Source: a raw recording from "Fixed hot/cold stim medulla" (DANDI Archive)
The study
The authors image live larval zebrafish while the water flowing past them is warmed and cooled, and ask how neurons of the medulla represent hot and cold.

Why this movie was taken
It is one of many recordings. Planes were recorded one after another, each during its own run of the same sequence; this is plane index 12 of fish 72 (5 dpf, nac -/-; Elavl3-H2B:GCaMP6s), not chosen for what it shows. The indicator sits in neuronal nuclei: each small spot is a nucleus, brighter when its neuron is active. One grey panel, 0-1068 s, 171 frames, each a 6.3 s average, so faster changes are blurred; 0.893 µm per pixel, field about 400 µm. Approximate temperatures: 25 °C at start; cooling 30-80 s to 20; warming 80-107 s to 25 and 137-165 s to 30; 195-215 s to 32; cooling 314-412 s to 20; cold until 498 s; warming to 24.5 by 546 s and 630-664 s to 31; cooling 732-811 s to 26 and 870-923 s to 19; warming 981-1009 s to 28; cooling 1024-1053 s to 26; warming to the end. Smoothed; contrast fixed; no motion or bleaching correction; focus may drift; orientation may be rotated or mirrored.

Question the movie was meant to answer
Does nuclear fluorescence in this plane change with water temperature, and if so where and when?

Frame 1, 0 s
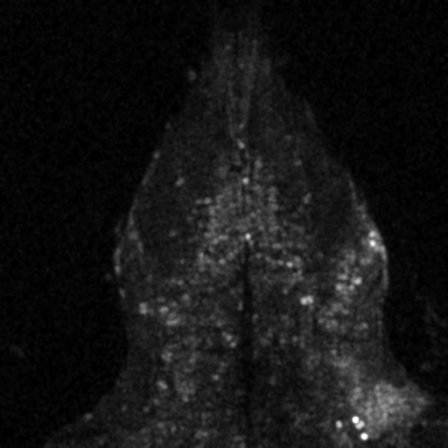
This is the hindbrain of a 5-day-old zebrafish larva, two mirror-image halves joined at a midline and tapering, probably caudally, toward the spinal cord. Neurons carry GCaMP6s in their nuclei. Firing admits calcium, some of which reaches the nucleus and brightens it, so each spot reports recent activity over seconds, smoothed further by the averaging. Baseline also depends on how much indicator a cell makes.

In other work on larval zebrafish, sensory neurons of the trigeminal ganglion carry temperature signals into the hindbrain, where circuits extract heating and cooling and shape swimming. The experiment warms and cools the flowing water to ask whether medullary neurons follow absolute temperature, its direction of change, or neither. Cells that follow temperature should repeat across cycles; cells tied to swimming or spontaneous activity need not.

At about 25 °C, before the first cooling, most nuclei are dim, packed beside the midline and in lateral clusters. A few stand out: a medial pair, a lateral group and cells near the margin on one side, plus a very bright trio near the broad end. The two sides do not match, perhaps because the plane is tilted. One frame cannot separate tonic firing from high expression, so this is only the reference state.

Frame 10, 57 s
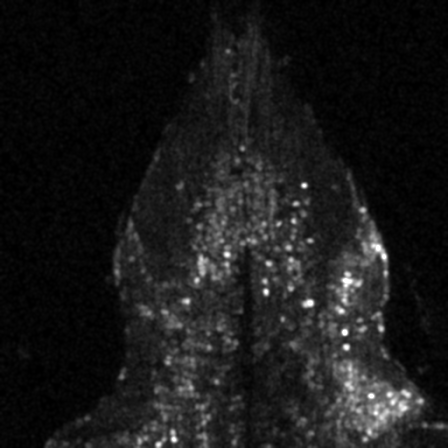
Hindbrain neurons are being recruited as the water cools, although the first of them rises at or slightly before the listed start of cooling. Most activity stays low through 18 s. By 25 s a nucleus in the mirror-image position to the medial pair is bright, and by 31 s the pair itself follows. By 50 to 57 s many more nuclei join: scattered cells on both sides of the midline, the lateral group, two cells just beyond it toward the broad end that were barely visible before, and the lateral mass near the broad end. The same depth of tissue stays in view while these cells rise, so calcium entry explains this better than focus drift.

The staggered recruitment may reflect different cold thresholds, or strongly driven cells crossing visibility first as nuclear calcium builds up slowly. One cooling ramp cannot separate cold from cooling, or either from swimming that cooling might evoke. The near-simultaneous rise on the two sides suggests a shared drive, but its timing leaves spontaneous or movement-related firing possible.

The bright trio had faded by 13 s, so its brightness was not stable high expression in a fixed plane; brief firing or early settling of focus could explain it.

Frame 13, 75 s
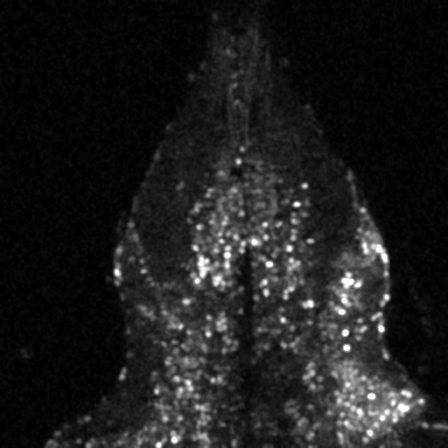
The cold response is broadening as the water nears 20 °C, but not all neurons keep climbing. Between 57 and 75 s many nuclei brighten on both sides of the midline, most clearly in the medial cluster opposite the early pair, in a cell at the narrow-end tip of the midline cleft, and in scattered cells toward the broad end. The lateral group and the two cells beyond it stay bright.

The early responders behave differently. The mirror-image nucleus opposite the medial pair has lost almost half its signal since 43 s, while the pair itself declines only slightly, by about a tenth from 57 s. The fading cell may adapt, respond to the onset of cooling, or be inhibited by later recruits, so it probably does not simply encode how cold it is.

Nuclei along the brain's margin brighten too. They climb gradually with the rest of the population while the tissue depth stays nearly constant, so they are probably cooling-driven as well and not merely coming into focus. Rewarming from 80 s will test which cells follow temperature.

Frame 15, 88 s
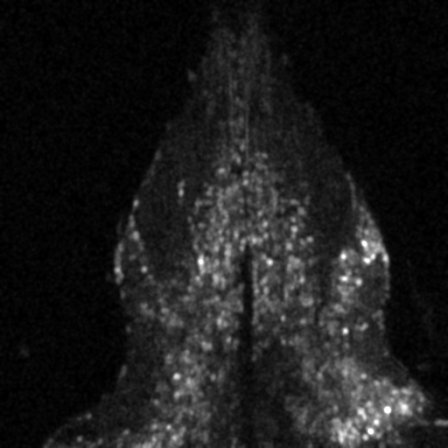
Neurons start to lose signal as soon as cooling ends, before the brain visibly moves. By 82 s, with much the same tissue depth still in view, the lateral group has lost about a quarter of its brightness and the margin nuclei more, while the medial populations have fallen by only about a tenth. The water is still near 20 °C, so loss of a drive tied to falling temperature, or adaptation, fits better than relief from cold.

At 88 s the comparison becomes less secure. Nuclei look smeared along the body axis, the midline cleft sharpens, margin cells drop out, fine structures in the narrow end are replaced, and a bright nucleus appears at the narrow-end edge of the lateral group. The brain is probably moving through the imaging plane as rewarming begins, perhaps through a thermal effect on the preparation, so the further dimming mixes movement with falling activity.

Of the two cells beyond the lateral group, the one nearer the broad end fades by 82 s while its partner stays bright at 88 s, as do a few lateral nuclei. Their persistence is compatible with continued firing or slow calcium clearance, since the water is still cool. Later cooling cycles in a stable plane are needed to judge the cold response.

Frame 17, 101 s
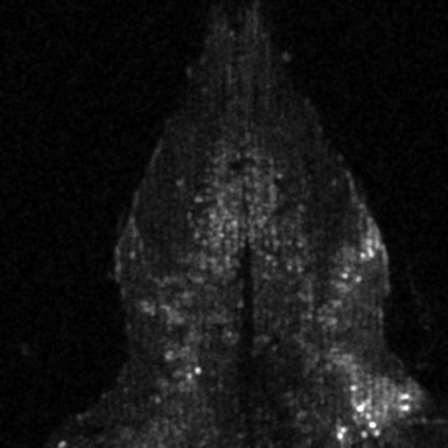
Most hindbrain nuclei keep losing signal as the water warms towards 25 °C, while a few neurons become prominent against that trend. The medial populations beside the cleft fade most by 94 s and further by 101 s. Of the two cells beyond the lateral group, the one nearer that group, still bright at 88 s, is gone by 94 s, whereas two lateral-group nuclei stay visible but dimmer. Falling activity and calcium clearance would fit, but margin cells also fade and a dark gap beyond the cleft's narrow-end tip becomes clearer, so continued tissue shift probably contributes.

Near the broad end, several nuclei on the lateral group's side stand out by 94 s and stay bright at 101 s; on the other side, a close pair appears only at 101 s. These could be neurons excited by warming, which in other work recruits hindbrain cells, or active cells carried into the plane. The warming from 137 s will show whether they respond again.

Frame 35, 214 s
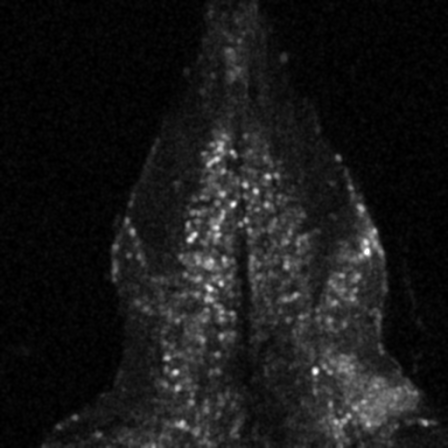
Medial hindbrain neurons stay largely quiet through the warming to 30 °C, then many brighten as the water nears 32 °C. From 119 to 195 s the populations beside the cleft change little. By 214 s dozens of nuclei stand out there, most strongly on the side opposite the lateral group, together with nuclei in the narrow end. The cleft shortens and margin cells brighten, so some movement probably contributes, but the depth of tissue in view is close to that around 151 to 157 s, when these nuclei were dim. A real, widespread calcium rise is therefore likely; a high heat threshold or heat-evoked swimming could produce it, and one event cannot separate these.

A single lateral nucleus near the margin, between the lateral group and the narrow end, brightens at 182 s and strongly at 194 s with the water near 29 °C, then dims by 207 s. It is a new, so far unrepeated, candidate for a heat-phase response.

The broad-end nuclei prominent at 101 s mostly fade by 119 s, several are bright again at 157 s during warming, and by 214 s they have faded despite hotter water. A few lateral-group nuclei near the margin are bright at 119, 157 and 214 s but dimmer between, so they do not simply track temperature.

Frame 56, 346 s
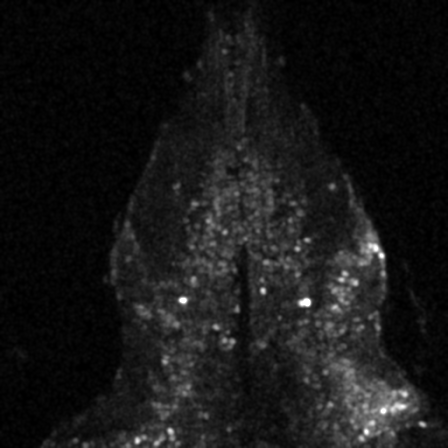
A small set of hindbrain neurons probably responds to cooling itself, because they light up while the water is still warm. By 327 s, about 12 s into cooling and after a drop of only 1 to 2 °C, a mirror-image pair of nuclei has brightened sharply. They had been dim at the same tissue depth between 282 and 320 s, so focal drift does not explain their onset. By 346 s, near 28 °C, they are joined by an immediate neighbour, a cell beside the cleft and several lateral-group nuclei. Absolute cold is an unlikely trigger. Positions match the medial pair and the opposite nucleus of the first cooling, so early activation has repeated. At 339 s many nuclei brighten for one frame, perhaps with a swim or tissue movement.

The medial burst at 214 s peaked at 220 s and was over by 226 s with the water near 33 °C, which argues against sustained heat coding there. Heat did accompany another response: from 226 to 251 s the lateral nucleus seen at 194 s and a mirror-image pair of margin nuclei near the narrow end were bright, then faded by about 276 s although the water stayed above 32 °C. They may be transiently heat-excited. Broad-end lateral nuclei brightened by 276 s, before cooling, so they follow something else.

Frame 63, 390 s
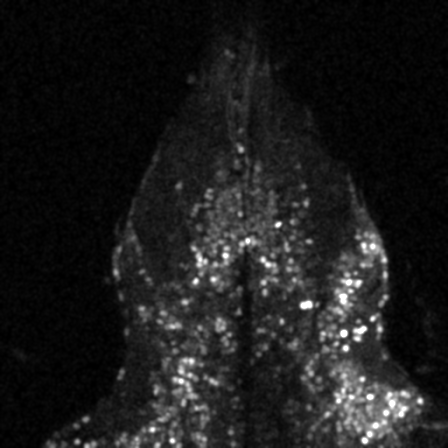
Cooling is now recruiting a second, larger population of hindbrain neurons, in an order that partly repeats the first cycle. The cell at the narrow-end tip of the midline cleft brightens by 358 to 364 s, and a cell beyond the lateral group toward the broad end by 364 s, followed by a second there by 377 s. Cells in matching positions lit up during the first cooling. From 377 to 390 s many nuclei join on both sides of the cleft, in the lateral group, along the margins and toward the broad end. If cooling is linear, the water falls from about 26 to 23 °C between 364 and 390 s, so these cells may have a colder threshold than the early responders, or integrate cooling for longer.

The early responders diverge: the adjacent nuclei stay bright, while their mirror-image partner fades after 364 s and has lost about half its signal by 390 s, perhaps through adaptation or inhibition. The tissue depth stays nearly constant from 346 to 390 s and the new nuclei brighten gradually, so both the recruitment and that loss are probably real calcium changes. Repeated recruitment strengthens the case for a cooling or cold response, though evoked swimming remains possible.

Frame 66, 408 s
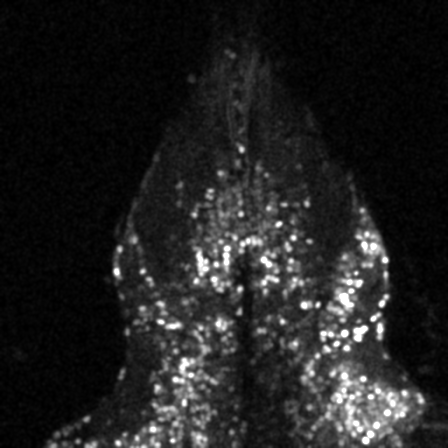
The cold-phase population keeps growing as the water nears 20 °C, while part of the early cooling response declines. Nuclei beside the cleft brighten on both sides, a row now caps its narrow-end tip where one cell dominated, and more nuclei light up in the lateral group and just beyond it toward the broad end. This resembles the broadening near 75 s, so recruitment late in cooling has repeated.

Of the two adjacent early responders, the one farther from the midline fades by 402 s, while its partner remains bright and a third nucleus beside them strengthens. Their mirror-image counterpart, already fading at 390 s, is dim by 396 to 402 s, as it was late in the first cooling. This supports an upper limit to how cold these cells stay active, through adaptation or inhibition, rather than a readout of cold.

The population's gain is steady from frame to frame between 390 and 408 s and the anatomy holds still, with margin nuclei climbing alongside the rest. The spread is therefore best read as calcium entry in many cells. The steady cold hold until 498 s will help separate sustained cold firing from responses to cooling.

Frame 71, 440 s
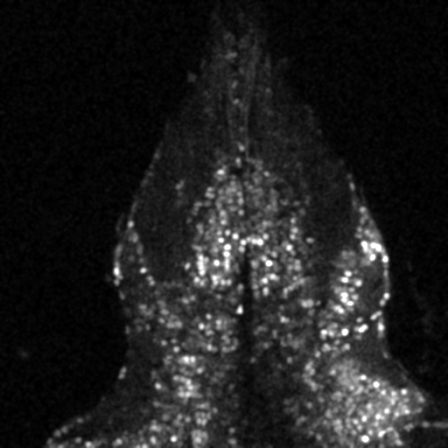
Cold alone does not hold the whole population at its peak. Population signal crests near 420 s, just after cooling ends at 412 s, and by 440 s it has lost over a quarter of its rise with the water still near 20 °C. The regions differ: the lateral group falls first, by about a third from 414 s, while neurons beside the cleft, including the row capping its narrow-end tip, decline less. Two nuclei between the midline and the lateral group hold until 421 s, then fade steadily to 440 s. The fading cells may adapt, or respond mainly to falling temperature with slow calcium decay; the persistent cells are candidates for cold-sustained firing, though half a minute is short given slow nuclear clearance.

One nucleus on the cleft's edge climbs through this period, most steeply from 414 to 433 s as its neighbours fade, so it may integrate cold or follow something else.

The brain slides back by about a micrometre along its axis as cooling stops, but the depth in view barely changes, so a shift of the plane is unlikely to explain a decline that differs between neighbouring regions.

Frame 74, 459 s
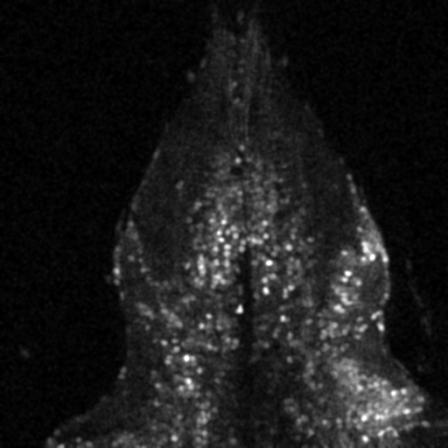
The cold-phase population keeps declining although the water stays near 19 to 20 °C, so most of these neurons do not seem to hold their signal on cold alone. By 459 s little more than a third of the population's peak rise remains. The row capping the cleft, which I had listed as a candidate for cold-sustained firing, fades stepwise from 440 to 459 s, and so do many medial nuclei on both sides. The bright cells on the broad-end side of the lateral group drop sharply by 446 s and are dim by 452 s. Adaptation, or a drive from falling temperature followed by slow nuclear calcium clearance, would fit. In other work, cooling larvae to 11 °C raised hindbrain calcium, which then stayed elevated until rewarming (PMC8996001); the fall here during unbroken cold is unlike such a passive effect.

A few cells resist the trend: the nucleus on the cleft's edge stays bright, as does one medial nucleus across the cleft, while another near it strengthens by 452 s. These remain candidates for sustained cold responses.

Margin nuclei fade with the rest. The depth of tissue in view hardly changes, so loss of calcium, not movement, is the likelier cause.

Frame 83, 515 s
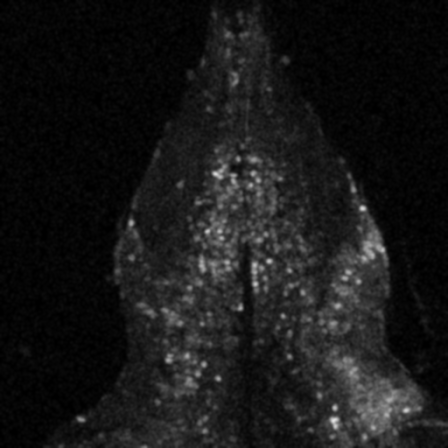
Some hindbrain neurons hold their signal through steady cold, while most of the others decline slowly. From 459 to 496 s the anatomy stays fairly stable: the nucleus on the cleft's edge remains bright, whereas the two strongest medial nuclei across from it and much of the lateral group fade gradually. With less drift to blame, this supports adaptation or calcium clearance in the fading cells, and sustained firing in the edge cell, though one cell could be following something else.

Warming starts at 498 s, and by 515 s the edge cell and most medial cold-phase cells have dimmed. A row lining the cleft on the lateral group's side, faint at 503 s, brightens, as do nuclei around the gap at its narrow-end tip. Warming could excite these cells, but streaks in the narrow end again give way to blobs, as at 214 s, and margin cells change. A shift in plane, perhaps thermal, probably contributes, so the edge cell's fall cannot yet be attributed to warming.

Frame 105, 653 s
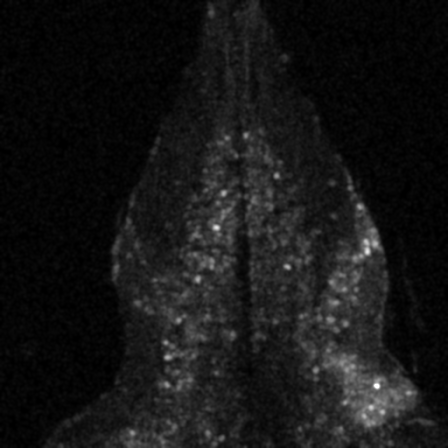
The early cooling responders fire again without any cooling. From 603 to 628 s, with the water steady near 25 °C and if anything drifting warmer, the mirror-image pair brightens on both sides together, peaks at 615 s and is dim by 634 s, just after warming begins. At similar depths before the second cooling they were dim, so movement alone does not explain this. Their shared timing suggests a common input, but falling temperature cannot be their only trigger; spontaneous or swim-related drive, or a preference for mild temperatures, is possible.

A few other neurons look like candidates for a response to warming. During the slow warming at 534 to 540 s, several lateral-group nuclei near the margin and one nucleus between that group and the midline are bright. They dim by 559 s, once the water holds near 24.5 °C, and nuclei in matching positions brighten again, less strongly, at 653 s. The plane lies at a similar depth at 540 and 653 s. The first episode includes a one-frame flare of most nuclei at 534 s, so movement-related firing remains possible.

Most medial neurons stay subdued near 29 °C. The row lining the cleft at 515 s is gone by 546 s as the cleft lengthens, so that brightening was probably largely a plane shift. Broad-end nuclei flare at 559 s during the hold.

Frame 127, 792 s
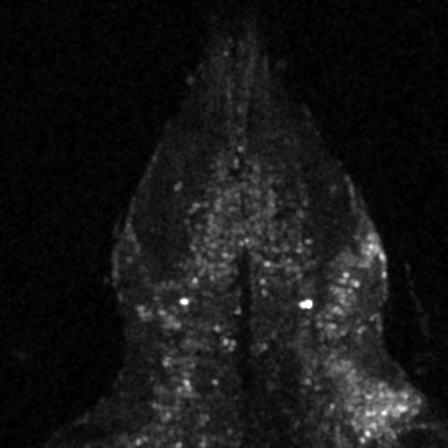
A small set of hindbrain neurons probably responds to falling temperature, even in warm water. Cooling began at 732 s; the mirror-image pair is dim at 748 s and switches on abruptly at 760 s on both sides, after a drop of about 2 °C, and the neighbour beside one member climbs from 766 to 785 s. All are bright at 792 s, with the water near 27 °C if cooling is linear, warmer than at the start of the recording. Positions match the early responders at 346 s, so this activation has repeated, although the same pair also fired at 615 s in steady water.

The cleft shortens and its narrow-end gap reopens between 748 and 779 s, so tissue shift may add to the lateral-group and medial nuclei emerging at 792 s. The pair's jump comes early in that shift and is probably calcium.

A heat-phase response also recurs. The lateral nucleus near the margin that lit up at 194 and 226 to 251 s is bright again from 691 to about 760 s, during the 31 °C hold and early cooling, and gone by 779 s, when the depth has also changed. Lateral-group nuclei near the margin are bright at 697 s, during the warm hold, weakening my warming interpretation for them; the nucleus nearer the midline did fade by 678 s, after warming ended.

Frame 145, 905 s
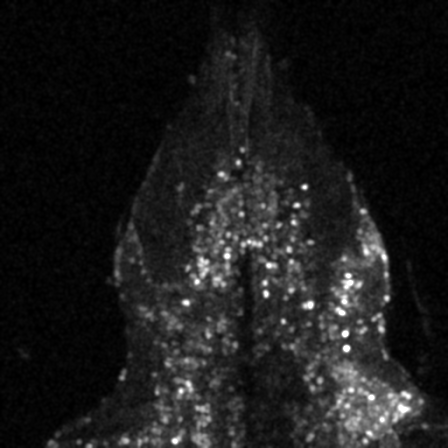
Renewed cooling recruits the large cold-phase population a third time, now after a pause that helps separate it from the early responders. While the water drifts from about 26 to 24 °C, lateral-group and broad-end nuclei bright at 810 s fade by 848 s, and most medial cells stay dim, apart from a brief flare of many nuclei at 822 s with a small movement. By 886 s, 16 s into cooling, the two cells beyond the lateral group light up with lateral-group and some medial nuclei; by 905 s dozens more join on both sides, including the row capping the cleft and nuclei along the margins. If cooling is linear, the water is then near 23 and 21 °C. The depth in view matches 792 s throughout, so calcium entry is the likely cause. A colder threshold fits, but so does faster cooling or evoked swimming.

The mirror-image pair, bright since 760 s, stays bright through the whole hold and is still bright at 905 s; only the neighbour beside one member dims. More than two minutes of signal, much of it with the water almost steady, makes fast adaptation to falling temperature unlikely. These cells may signal water that is mildly cool relative to recent warmth.

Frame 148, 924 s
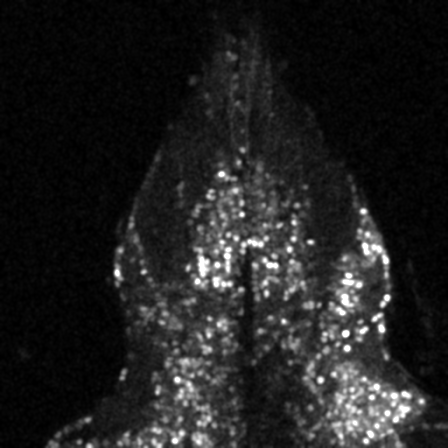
As the water nears 19 °C, the hindbrain's cooling responses separate further: the large cold-phase population climbs while the early responders shut down. Medial nuclei gain signal steadily from 905 to 924 s on both sides of the cleft, most strongly opposite the lateral group, and the row capping the cleft stays bright. The mirror-image pair and its neighbour fall instead, all beginning by 911 s and dim by 917 to 924 s. They also shut off late in the two earlier deep coolings, between roughly 20 and 23 °C, despite very different times since their onset. That favours a cold limit on their firing, or inhibition by cells recruited in deeper cold, over adaptation that simply runs with time, though this movie cannot show such a connection.

A few nuclei on the outer edge of the medial population, on the lateral group's side, also fade by 924 s.

Margin nuclei and the broad-end cluster brighten smoothly with the rest while the depth in view stays constant, so these gains are probably calcium too. Neighbours moving in opposite directions in the same tissue support this.

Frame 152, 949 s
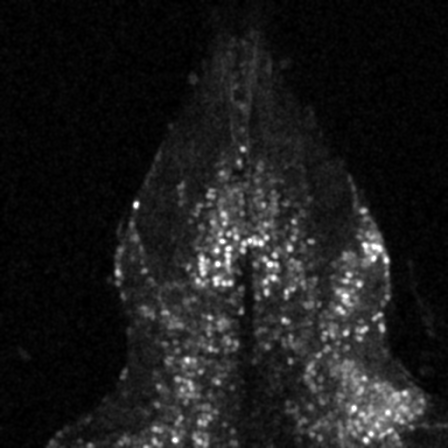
Most of the cold-phase population is already losing signal although the water is near 19 °C and rewarming has not begun, so cold alone again fails to hold its peak. By 949 s the population has lost nearly half of its rise. The two cells beyond the lateral group stay bright at 930 s. The one nearer the broad end then falls to half by about 945 s and its partner some 7 s later, the order seen around 82 to 94 s and again between 427 and 452 s. Because the order appeared in both later cycles before any warming, warming is not needed to switch them off. Adaptation, or loss of a drive tied to falling temperature followed by slow calcium clearance, fits better.

The row capping the cleft and the medial nuclei on both sides near its tip fade less, perhaps because their firing lasts longer. At 459 s that row faded too, so this need not be sustained cold coding.

Most margin nuclei and the broad-end lateral mass fade alongside, while one margin nucleus brightens on the opposite side. The tissue depth in view hardly changes, so falling calcium is the main explanation.

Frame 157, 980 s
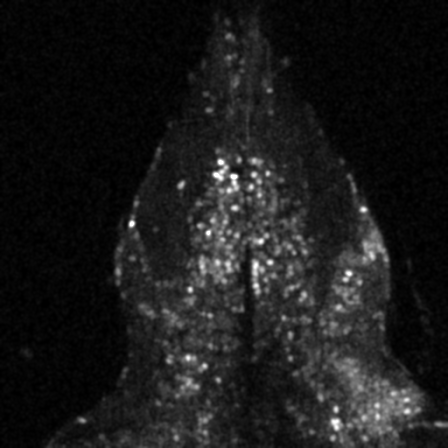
Through the cold hold, the cold-phase population keeps losing signal slowly, and then the plane shifts again as the first slight warming begins. From 949 to 967 s the cleft and narrow end change little while many lateral-group nuclei and medial nuclei on both sides dim gradually. Adaptation, or slow calcium clearance after cooling ended, fits this steadier part. The row capping the cleft outlasts many neighbours, staying bright to 961 s and fading only modestly by 967 s. The nucleus on the cleft's edge that stayed bright through the previous cold hold is only weakly bright this time, so its sustained cold response has not repeated.

By 974 s, and more strongly by 980 s, the capping row breaks up, a row lining the cleft on the lateral group's side brightens, and nuclei light up around the narrow-end gap. Narrow-end streaks become blobs and one margin nucleus is replaced by another, as expected from tissue movement.

The same combination appeared at 515 s, also soon after warming began. Here the water has risen by less than 1 °C since 971 s, so movement of the preparation with the first warming is a likelier cause than a strong warm response. Firing near the gap may still add to its brightness.

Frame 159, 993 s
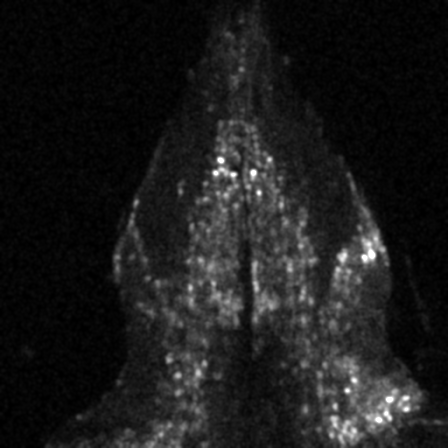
Warming from about 19 °C begins as most medial neurons keep losing signal, followed by another large shift of the brain through the plane. From 980 to 986 s the cleft and the row lining it look similar while medial nuclei dim on both sides, so falling calcium probably contributes, though one margin nucleus also fades.

By 993 s the cleft reaches much farther toward the narrow end, the medial cell sheet extends with it and the broad-end midline darkens. Medial losses in this step cannot be read as neurons switching off. Three nuclei by the gap on one side, and one opposite, stay bright through both steps, which suggests active or strongly labelled cells.

Lateral-group nuclei near the margin and broad-end lateral nuclei become much brighter. A few had begun rising by 986 s, before the large shift, and similar cells brightened in earlier warmings, so warming excitation is plausible. They were also active during holds, and movement-related firing remains possible.

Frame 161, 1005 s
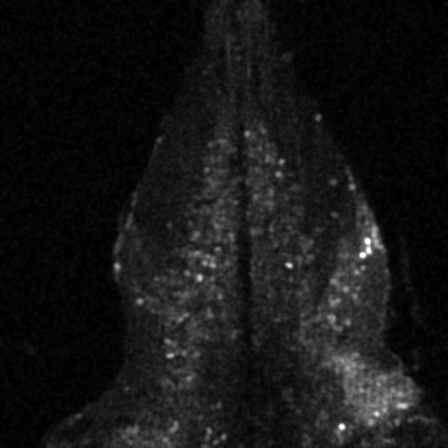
A few neurons remain good candidates for warming excitation as the water probably reaches the mid-20s °C, while most of the scene is reshaped by the brain moving through the plane. The lateral-group nuclei near the margin stay very bright at 993, 999 and 1005 s despite changing surroundings. The nucleus between that group and the midline brightens by 999 s and persists at 1005 s; a cell in a similar position was bright in the two previous warmings. A nucleus roughly opposite it across the midline does the same, perhaps a bilateral partner.

The medial dimming cannot be read as silencing. By 1005 s the cleft runs through where the gap was, narrow-end blobs become streaks and the bright nuclei by the gap vanish. The cleft also lengthened during the warming around 540 s, so heat may displace the tissue.

Broad-end lateral nuclei fade from 999 s while warming continues, and that mass turns diffuse by 1005 s, which weakens my case for warming excitation there without excluding it.

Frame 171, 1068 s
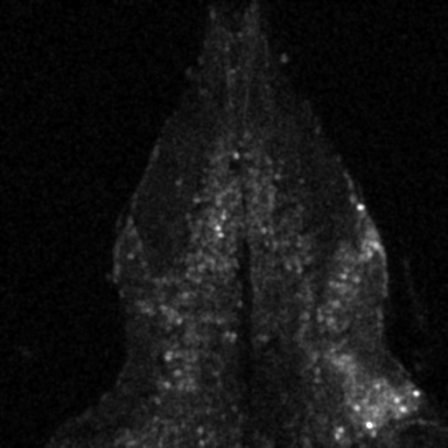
The warming-excited candidates fall quiet once warming ends (about 1009 s). By 1018 s the bright lateral-group margin nuclei, the nucleus between that group and the midline, and its opposite partner have faded. The plane moves too, but by 1037 to 1043 s the depth in view again resembles 1005 s and those cells remain dim, favouring falling calcium over lost focus.

The mild cooling from 28 to 26 °C recruits no clear broad cold-phase response, which fits a need for deeper or faster cooling, although for most of it the plane lies well away from where that population was seen, so this is a weak test. One member of the mirror-image set does respond, brightening from 1037 s to a peak at 1049 s near 26 °C and dark again by 1055 s as warming resumes, though its counterparts across the midline do not show at this depth. A few medial nuclei that stand out at 1068 s lie nearer the narrow end and are different cells.

The cleft shortens from 1049 s and its gap returns by 1068 s, opposite to its lengthening on warming, so temperature probably displaces the tissue with a lag. Broad-end nuclei reappear during cooling as that mass resolves, further weakening warming excitation there.

